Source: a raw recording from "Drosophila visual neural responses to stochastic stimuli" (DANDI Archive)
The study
The authors image neurons of the motion-detection circuit in the optic lobe of living fruit flies during visual stimulation. They alter ion channel expression in single cell types to ask how input timing relates to the speed tuning of the direction-selective T4 (light-edge) and T5 (dark-edge) cells.

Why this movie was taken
It is one of many recordings made to compare manipulated and control flies. This female is, going by its label (T4T5_GC6f_Mi4), a genetic control: Mi4 driver, no manipulation. T4 and T5 express GCaMP6f, brighter when calcium rises; two-photon, 930 nm excitation. Left panel: fluorescence. Right panel: dF/F against each pixel's 25th percentile in this clip, from -73.5% (black) to +459.9% (white), dim pixels damped. The clip covers 0 to 59.69 s, the first 780 of 12762 raw frames, 4 averaged per frame (about 0.31 s), using the stated 13 Hz (the series header says 3 Hz, taken to be an error). Visual stimuli were used, but what was shown during this clip, and when, is not stored. Scale not recorded; view may be rotated or mirrored. Frames appear already motion-corrected, so black margins and jumps can occur; 23 raw frames were moved back. Stripes or uniform flicker are probably stray stimulus light. Bleaching is not corrected. The clip was not chosen for its content and may be uneventful.

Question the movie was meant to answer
Do T4 and T5 calcium signals change during the session in a control fly, and if so where, when and by how much?

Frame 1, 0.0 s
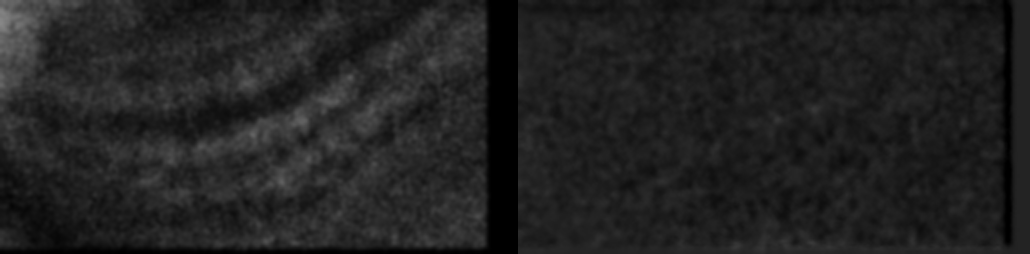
T4 and T5 are the fly's first direction-selective neurons for, respectively, moving light and dark edges. T4 dendrites lie in medulla layer 10 and T5 dendrites in the first layer of the lobula. Both send axons to the lobula plate, where four subtypes of each, tuned to four cardinal directions, terminate in four stacked layers. From other work, T4 compares inputs from neighbouring points in visual space: fast excitation from Mi1 and Tm3, flanked by slower signals that include GABAergic inhibition from Mi4. The study asks whether the timing of such inputs sets speed tuning. This fly carries the Mi4 driver without a manipulation, so its T4 and T5 cells should show normal responses.

The curved, roughly parallel bands of GCaMP6f are probably lobula plate layers packed with axon terminals, their slight graininess fitting clustered boutons. A dark gap separates a fainter band from two brighter ones, but brightness here mixes expression, depth and resting calcium, so it does not rank activity. The bright patch at one corner could be cell bodies or other T4/T5 neurites. Calcium is near baseline now: dF/F is low and almost uniform, with no layer standing out. This could mean no effective motion is being shown, but stimulus timing is unknown.

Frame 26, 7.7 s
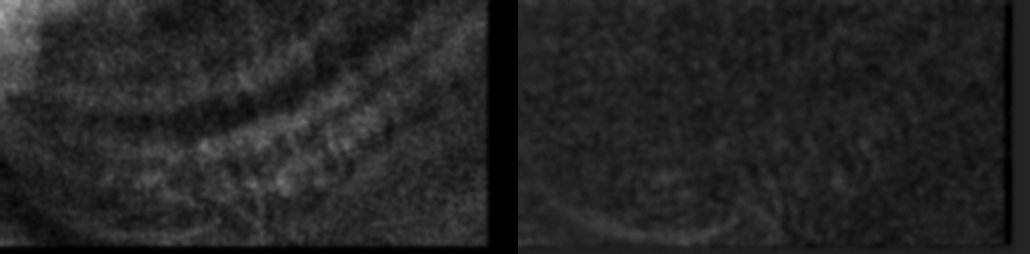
Small groups of T4/T5 terminals now show brief, local calcium rises, while most of the neuropil stays near baseline. One spot brightens in the outer part of the bands at 2.5 s and lasts about a second; another, farther along, peaks at 3.4 s and has faded by 4.3 s. A patch near the opposite end of the outer bands also peaks at 3.4 s, weakens and flickers up again at 6.5 s, while a neighbouring spot appears at 5.2 s and fades over about a second. All are weak, reaching at most about 100 percentage points of dF/F above their surroundings. Because the lobula plate is retinotopic, such patches could be columns responding to local motion or contrast, but spontaneous activity fits equally well. A whole-layer response, expected from wide-field motion in one direction, is absent.

By 7.7 s a thin arc with oblique strands appears beyond the bands, in both fluorescence and dF/F, as the bands' texture shifts. This is more likely neurites or a neuropil boundary moving into focus than a calcium rise.

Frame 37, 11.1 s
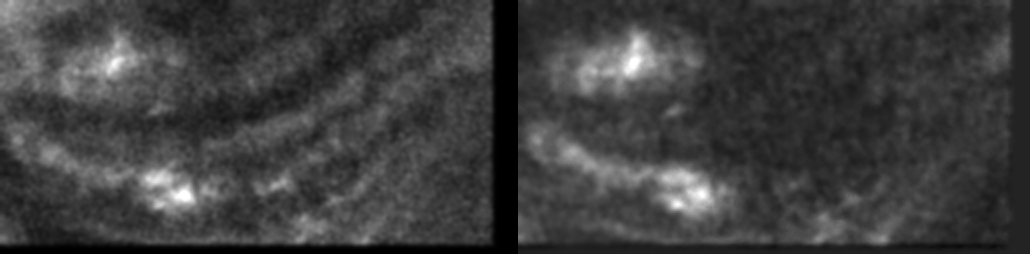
T4/T5 neurites now show a strong calcium response that travels along the bands, the first clear event in this clip. It has a prelude: from about 8 s the background brightens evenly, by a similar amount in bright and dim tissue. That is what stray light from a brightening visual display would do, not a calcium rise. Weak branched strands in the outer bands and patches near the far end stand out between 8.3 and 9.2 s; local responses to the brightening or a focus shift could explain them.

At 10.5 s one end of the outer bands brightens, with a faint patch beginning in the region across the dark gap. By 11.1 s the strongest outer signal has advanced along the band, leaving a dimmer trail, while the patch across the gap has grown and extended the same way, its peak close to the top of the dF/F scale. In a retinotopic map, this is what a moving edge or bar would produce as it excites neighbouring columns in turn. Because the display seems to be brightening, a bright edge, and so T4, is the likelier source.

Both active strips lie well away from the gap: the outer one in the deeper outer band, the other on the far side of the region across it. They could be two lobula plate layers, or terminals facing T4 or T5 dendrites. The opposite half of the bands remains mostly quiet.

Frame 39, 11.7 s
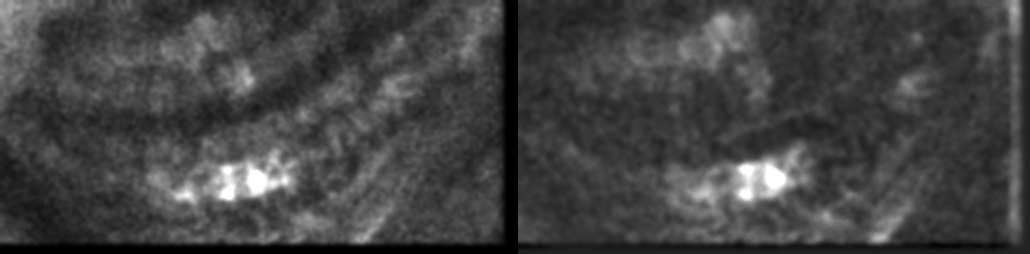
The travelling T4/T5 response keeps advancing along the outer bands, with new neurites recruited ahead while those behind recover. The front reaches farther by 11.4 s, and by 11.7 s the strongest foci, now at the top of the dF/F scale, have moved on again. The end of the band that was active at 11.1 s is dimmer by 11.4 s and close to baseline by 11.7 s, a decline over well under a second that suits calcium clearance and GCaMP6f decay. This sequence strengthens the case for an edge or bar crossing successive columns. The compact foci are probably clusters of boutons.

Across the gap, activity also shifts forward but weakens and breaks into patches, so the two regions are not simply copying each other. They may differ in tuning, or tissue movement may have changed the cells in focus. A small separate spot in the opposite half, seen at 11.4 and 11.7 s, does not fit a single front; local or spontaneous activity, or movement, could explain it.

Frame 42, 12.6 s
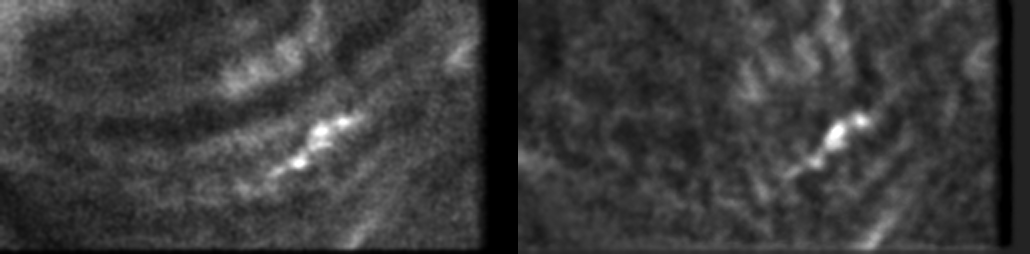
The T4/T5 response is still travelling, and it now occupies a narrower strip of the outer bands. Between 11.7 and 12.3 s new foci light up ahead while those behind fade. By 12.6 s the tip has moved only slightly farther, but peak calcium has passed from the trailing foci to the leading ones. Active terminals now form a thin beaded string, with adjacent bands largely quiet. This fits boutons of one lobula plate layer, and so of cells sharing a preferred direction, though a focus shift could also narrow it.

Across the gap, weaker activity keeps pace, and at 12.0 to 12.3 s it resolves into spaced strands running across the band before blurring at 12.6 s. Such strands suggest columnar neurites, but T4 and T5 axons enter the lobula plate column by column as well, so regular spacing does not favour dendrites over a second lobula plate layer. Widespread faint streaks at 12.3 s probably reflect tissue movement. The separate spot in the opposite half has faded, but another, nearer the far end, is present from 12.0 to 12.6 s.

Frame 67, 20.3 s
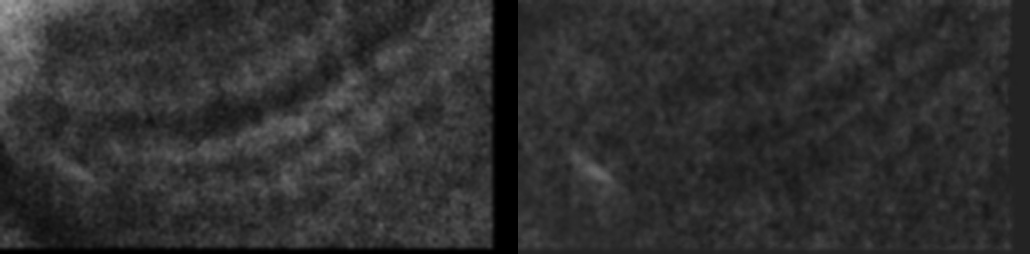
The T4/T5 neurites that formed the beaded string have returned to baseline, and activity appears in terminals farther along the outer bands before dying out. The string is gone by 13.8 s. Two strong clusters then light up ahead of its former position, peaking at 15.1 s, and by 16.6 s weaker foci lie nearer the far end. At the front's earlier pace it would have reached the clusters about 1.5 s sooner, so a separate local response is likelier, although a front slowing toward the edge of the map remains possible. The foci span adjacent bands, unlike the string. A further pair of patches, one on each side of the gap, rises in place from 17.5 s, peaks at 18.5 s and fades by about 20 s. The stray background light stays high until about 20 s, so these events do not accompany another large change in display brightness.

At the end where the response began, one short, slender process behaves differently. It lies at about the depth the travelling response used. It brightens at 15.4 s, dips near 16 s, peaks near 18 s and remains distinct, though weaker, at 20.3 s. Its long, fluctuating signal suggests repeated or sustained calcium in a single neurite or small bundle, perhaps spontaneous, while the nearby bands stay near baseline. Drift through focus remains possible.

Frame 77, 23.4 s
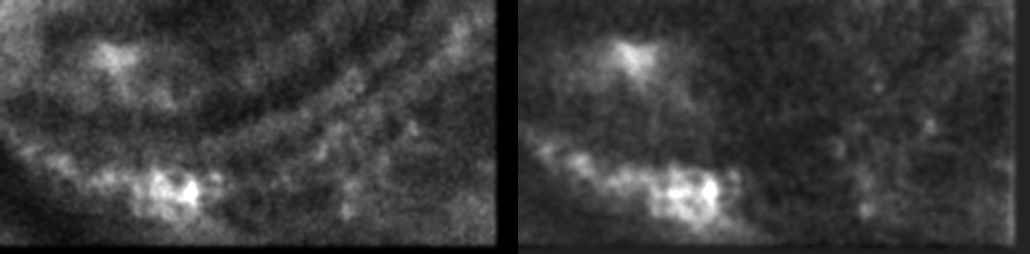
T4/T5 neurites mount a second strong calcium response, beginning at the end of the outer bands where the slender process lies. That process loses its signal between 20.0 and 20.9 s, a rate that GCaMP6f decay could explain without a focus shift. After about two seconds of near-baseline calcium there, the outermost edge brightens at 22.8 s as a diffuse strip. By 23.4 s the response is a beaded trail ending in a cluster near the top of the dF/F scale, with a strong patch across the gap.

This repeats the arrangement, depth and starting end of the event that began at about 10.5 s, roughly 12 s earlier. A repeated moving stimulus would explain it, though two events cannot establish a period. This time the stray background light is falling, from about 20.5 s, whereas it was rising before the first response. A dark edge moving the same way, and so T5, is therefore the likelier source now. T4 and T5 cells with the same preferred direction share a lobula plate layer (PMC6361130), which would explain why the same bands respond to both.

In the opposite half, weaker foci appear from 21.8 s, before the main response, and span adjacent bands. They are therefore not its leading tip; local or spontaneous activity is possible.

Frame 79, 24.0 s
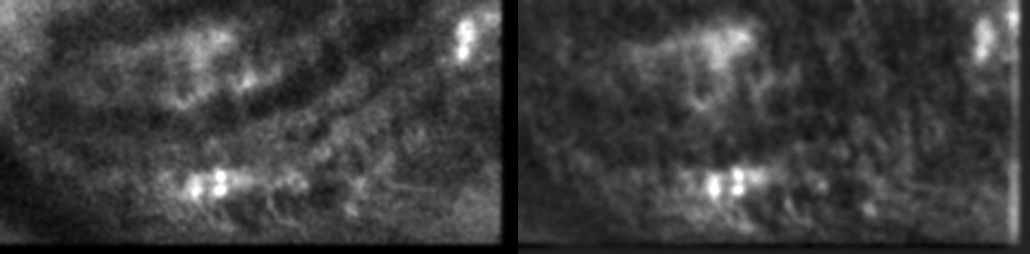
The second T4/T5 response follows the course of the first: activity moves away from the end where it began, and the neurites behind it recover. By 23.7 s the beaded trail has faded to a weak residue, while the leading cluster condenses into two foci at the top of the dF/F scale. By 24.0 s these foci hold their position but dim, and weaker ones appear just ahead. Across the gap, the compact patch spreads forward at 23.7 s into a hooked band of activity, whose strongest part has moved farther by 24.0 s. The paired advance fits a moving edge or bar crossing successive columns.

At the far end of the outer bands, a separate cluster rises at 23.7 s and sharpens by 24.0 s, far ahead of the front. A separate spot also appeared in that half about 0.9 s into the first response. A second stimulus feature could explain both, though I cannot confirm that the same terminals are involved. Faint oblique streaks at 24.0 s accompany a tissue shift, so focus may contribute to the smaller changes.

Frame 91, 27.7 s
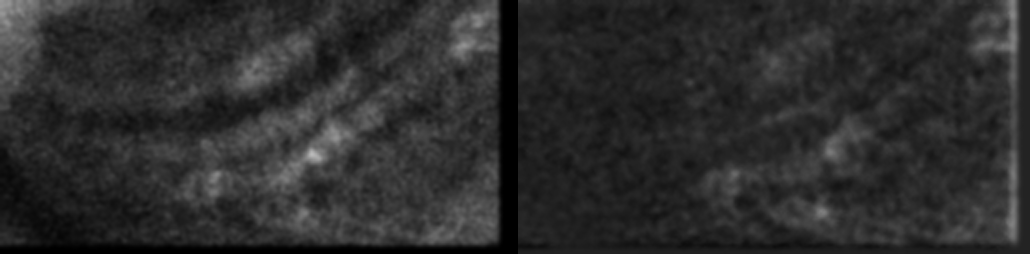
The second T4/T5 response completes its advance, then gives way to weaker activity that stays in place. By 24.6 s the two strong foci have faded, a chain of terminals is active farther along the outer bands, and a compact focus has formed farther along across the gap. By 25.2 s most of this has subsided, leaving one distinct spot farther out, as expected if an edge or bar had moved past these columns.

From 25.5 s, calcium appears to rise again near the position of the earlier paired foci, along with other outer-band spots and a broad patch across the gap. These sites brighten to about 26.5 s without a clear sequence, then fade by 27.7 s. The stray background light only falls over this interval, reaching its low level by about 27 s, so a following bright edge is unlikely to be the trigger. Rebound or residual excitation, another local feature or spontaneous activity could re-excite these sites. Oblique strands and a thin process sharpen at the same time, so a focus shift may account for part of it.

The far-end cluster remains bright until about 27.1 s, outlasting the travelling response, so it is not simply its leading tip.

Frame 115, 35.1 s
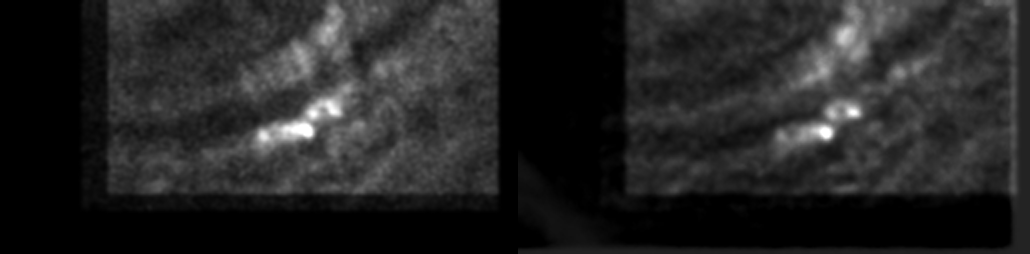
T4/T5 neurites mount a third strong response after several seconds near rest, and this one starts from the opposite end. As the earlier stationary activity fades, calcium rises modestly in terminals farther along the outer bands, spanning adjacent layers at 28.9 s. By 30.2 s and at 31.4 s the neuropil is almost uniformly at baseline. The stray background light begins to rise again at about 32 s, suggesting a brightening display. Scattered spots and fine branched processes then stand out in the outer bands, strongest from 32.6 s, much as they did before the first response. They weaken by 33.8 s, when a separate cluster appears nearer the far end.

At 34.5 s strong activity enters across the gap near the far end, where the first two fronts were heading. By 35.1 s bead-like foci in the outer bands have also reached the top of the dF/F scale, and both strips have shifted back toward the end where the earlier responses began. The active outer strip is now the band next to the gap, not the deeper one used before. A reversed edge exciting cells with the opposite preferred direction, in a different lobula plate layer, would produce exactly this. The recurrence about 12 s after the previous event supports a timed stimulus. A large tissue displacement makes amplitudes uncertain through focus, but it could not choose a new layer and reverse the direction.

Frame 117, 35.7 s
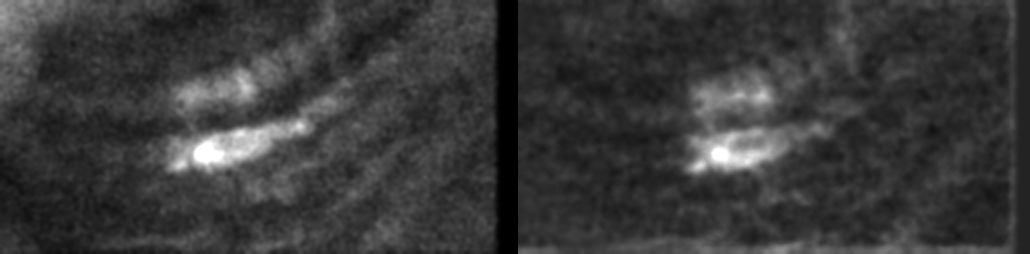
The third T4/T5 response is also a travelling one, and it runs opposite to the first two: over 0.6 s activity spreads back toward the end where they began, with new terminals recruited ahead while those behind decline. The focus that was brightest at 35.1 s stays in place and dims, so tissue displacement alone cannot explain the advance. By 35.4 s calcium extends as a continuous strip well beyond that focus, and by 35.7 s its peak sits near the leading tip. This fits a moving edge or bar crossing the same columns in reverse, at similar speed.

The strip follows the outer band next to the gap, while the deeper band that carried the first two responses stays quiet. Across the gap, activity advances in step and now lies close to the gap, not on the far side. Each direction of travel therefore recruits its own pair of depths. In other flies, T4/T5 axons are sorted by preferred direction into four lobula plate layers (PMC5582866), so both regions are probably lobula plate, with two layers on either side of the gap. Dendrites of all four subtypes share one medulla or lobula layer and would not be expected to switch depth with direction.

At 35.4 s the activity across the gap resolves into regularly spaced strands, as in the first response, which fits columnar axons.

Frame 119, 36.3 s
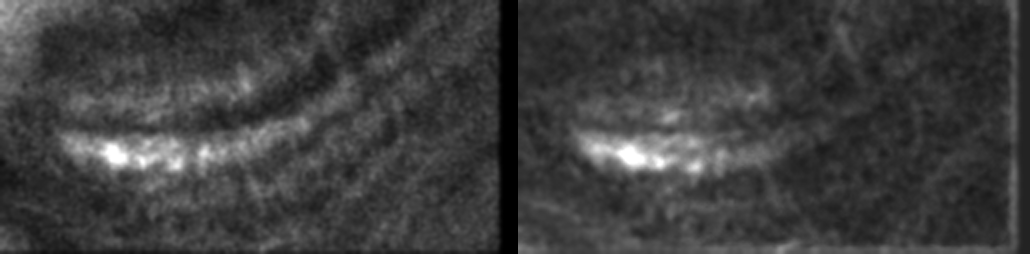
The third T4/T5 response keeps advancing, handing activity from one group of neurites to the next. The front moves ahead in both steps, while the focus brightest at 35.7 s stays in place and dims by 36.0 s. Two foci just ahead then carry the peak and fade in turn by 36.3 s, when a cluster still farther along reaches the top of the dF/F scale. This in-place rise and fall again argues for an edge or bar exciting successive columns rather than tissue sliding. The trail dims within about 0.3 to 0.6 s but stays above baseline.

At 36.0 s the strip resolves into two beaded rows around a dimmer core; by 36.3 s the row farther from the gap dominates. They could be two layers, or boutons at two depths in one layer.

Across the gap, the compact patch collapses into a faint, broad band that reaches about as far, with one small spot. As in the first response, the two regions share timing but not strength. The columnar strands are no longer clear, so their identity stays open.

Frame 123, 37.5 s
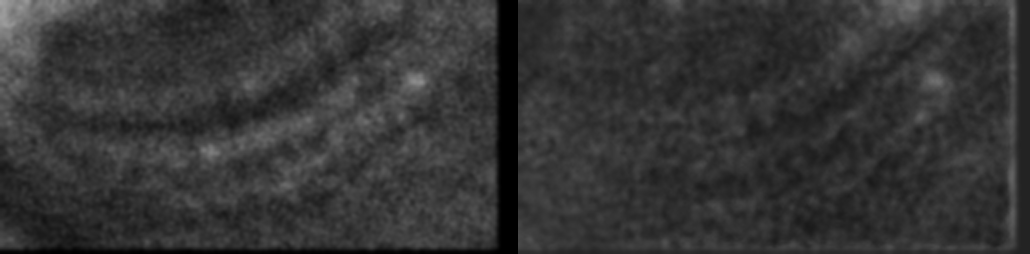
The third T4/T5 response ends within about a second. At 36.6 s activity reaches terminals beyond the earlier tip, out to the edge of the view, while the strongest cluster has already lost much of its signal. No new front follows: the foci dim together to a weak, diffuse residue at 36.9 s, barely detectable at 37.2 s and at baseline by 37.5 s. This stepwise decline suits GCaMP6f decay and calcium clearance after excitation ends. The edge or bar probably passed beyond the columns in view, though the stimulus may have stopped. Across the gap, most of the broad band fades sooner, by 36.6 s, again with its own strength and time course.

In the opposite half, behind the front, small foci rise in the outermost band at 36.9 s. One weakens to a thin streak, then a compact spot appears slightly farther along at 37.5 s, with a soft patch across the gap. Local responses, spontaneous activity or focus changes could explain these weak signals.

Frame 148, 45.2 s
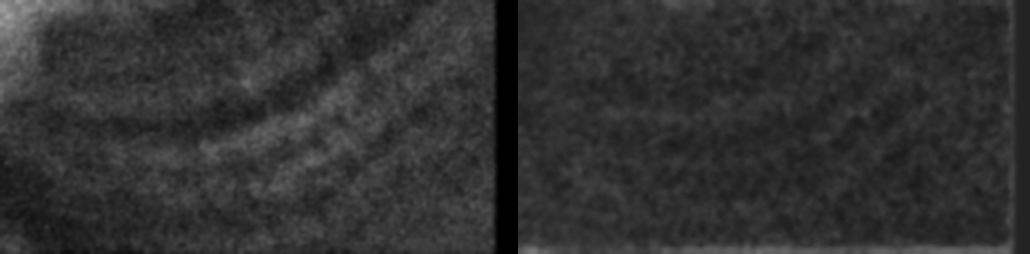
T4/T5 activity narrows to a few neurites at the end where the third response began, then the whole neuropil returns to rest. The compact spot seen at 37.5 s peaks at 38.2 s, and a second, elongated focus with a slender process beyond it peaks about a second later, at 39.1 s. Tissue displacement disturbs the view at 38.8 s, but both foci are strong just before or after it, so the rises are not produced by that jump. The first spot has nearly gone by 40.0 s, while the elongated focus is weaker but still clear. By 41.2 s only faint thin processes remain, and by 42.8 s the area is at baseline.

Local activity that followed the first response included a slender process at the other end of the bands, so in both cases one or a few neurites lit up behind the front after it had passed. This could be a late, local response to another stimulus feature; spontaneous activity or focus changes also fit.

From 42.8 to 45.2 s, the bands remain visible with almost no dF/F signal, so the terminals are in view but quiet even though the stray background light is still high. A bright, unchanging display evidently does not drive them, as expected of motion detectors. If the roughly 12 s spacing holds, another travelling response would be due near 47 s.

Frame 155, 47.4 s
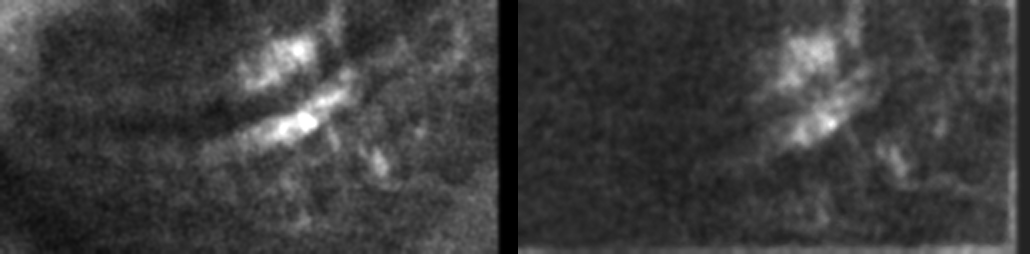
T4/T5 neurites begin a fourth strong response, close to the roughly 47 s predicted from the earlier spacing, and it starts from the same end as the third. The neuropil is still at rest at 46.2 s. By 46.8 s calcium fills a branched patch of the outer bands and a thin process reaching across the dark gap. By 47.1 s the outer activity has extended along the band next to the gap and a compact patch has risen across the gap. By 47.4 s both have grown and moved on together, in the third response's direction, while the starting branches fade. The stray background light has begun to fall, as around the second response, so a dark edge and T5 are the likelier source. So far two responses ran one way and two the other, one of each pair during brightening and one during darkening. Bright and dark edges shown in turn for each of two opposite directions would explain this, although the stimulus record is missing.

The crossing process suggests that some neurites physically link the two active regions. An axon passing between lobula plate layers would fit the direction-dependent depths, though a process running to dendrites cannot be excluded.

A smaller focus in an adjacent outer band strengthens almost in place, so it is not part of the moving front. The neuropil ahead stays mostly quiet.

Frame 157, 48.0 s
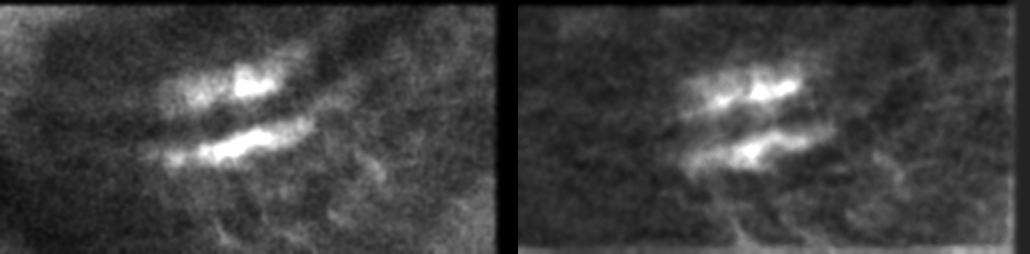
The fourth T4/T5 response strengthens sharply and keeps travelling, now with both regions close to equally strong. By 47.7 s calcium reaches the top of the dF/F scale on both sides of the gap, while the neurites leading across the gap at 47.4 s already dim. By 48.0 s the active strips overlap their former positions, but their peaks have moved on at a steady pace, weaker activity extends well ahead in both regions, and the rear of the outer strip declines. Fresh recruitment ahead of declining neurites again fits an edge or bar exciting successive columns.

Across the gap, the response no longer weakens as it advances, unlike in the third pass, which ran the same way through the same depths. If the third pass was a bright edge and this one a dark edge, T5 may drive these columns more strongly than T4, but a change of focus between passes could do the same. Activity here is strongest along the gap-facing border, with two prongs extending away from it at 47.7 s. In the first two passes the far side of this region was the active part, which again suggests two layers with different preferred directions.

The separate outer-band focus fades to a thin streak. Oblique strands appearing beyond the bands at 48.0 s accompany a tissue shift, so probably reflect focus.

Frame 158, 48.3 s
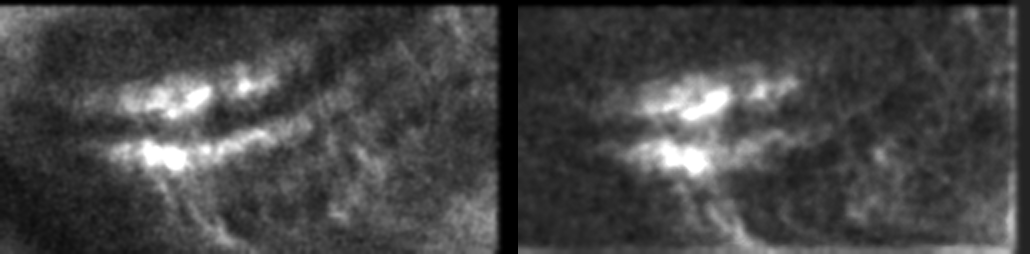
The fourth T4/T5 response hands activity to fresh neurites on both sides of the gap almost in step. In the outer strip, two adjoining foci that were only weakly active at 48.0 s now reach the top of the dF/F scale, while the previous peak has dropped to a dim trail. Across the gap, an elongated focus ahead of the old one takes over. The old focus remains visible in place but weaker, so recruitment and not sliding tissue carries the advance. Fainter signal already extends farther ahead in both regions, as expected for an edge or bar reaching the next columns. Across the gap the peak still hugs the gap-facing border, and a faint bridge crosses between the regions.

Paired thin processes now run from near the active outer cluster away from the bands. They could be axons or primary neurites of the responding cells, sharing their calcium rise, which makes the earlier focus-only explanation less certain. Other faint strands also shift, however, so focus may still contribute.

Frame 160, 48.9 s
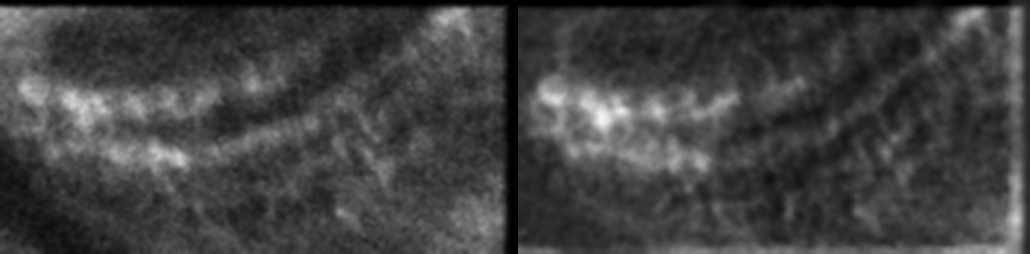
The fourth T4/T5 response nears the edge of the view, and the neurites across the gap now carry it more strongly than the outer strip. Across the gap, the elongated focus dims by 48.6 s as regularly spaced foci light up ahead; by 48.9 s these also fade, and the peak passes to a cluster farther along, with a rounded spot at the leading end. This stepwise handoff fits an edge or bar exciting successive columns, and the even spacing suggests column-sized units.

In the outer strip, the front keeps pace but its peak shrinks as it advances, and nothing ahead matches the two strong foci left behind. This reverses the imbalance of the third pass, which used the same depths, so neither region is consistently weaker; edge contrast, tuning or focus could explain it.

The paired processes dim alongside the outer foci, consistent with shared calcium. However, a thin arc and oblique strands sharpen as the tissue shifts, so focus may contribute, including to the brightening spot at the end where this response began.

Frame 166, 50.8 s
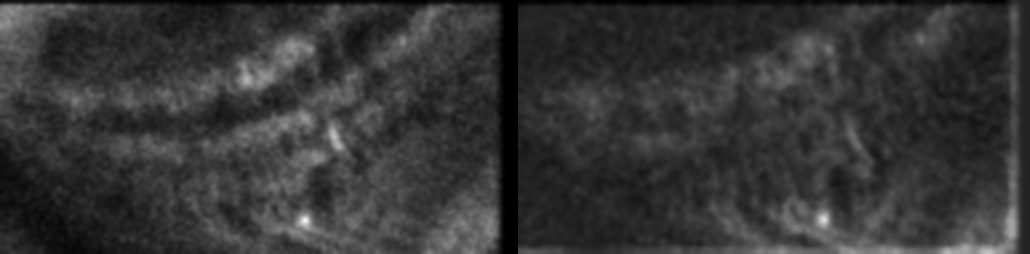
The fourth T4/T5 response ends on both sides of the gap, quickly at first and then in a plateau. Most calcium signal is lost between 48.6 and 49.2 s, and no fresh neurites are recruited ahead. The leading cluster across the gap dims in place. A weak residue holds almost level in both regions from 49.2 to 50.2 s, at less than a quarter of the peak outside the gap and about a third across it, and is near baseline by 50.8 s. The edge or bar has probably left these columns. A level residue that ends within about 0.6 s suggests weak continuing excitation more than slow clearance alone, although the stray light is falling and the tissue shifts over the same second.

Behind the front, terminals at the end where this response began rise to a compact, moderate peak at 49.5 s, then fade to a faint spot. Local activity followed the third pass in that half too, but at other sites and later, so a shared stimulus feature is only one possibility.

From 50.2 s, a slender process and then a compact spot sharpen beyond the outer bands, while the neuropil across the gap brightens modestly behind the front. Surrounding strands change together, suggesting a focus shift more than a new response.

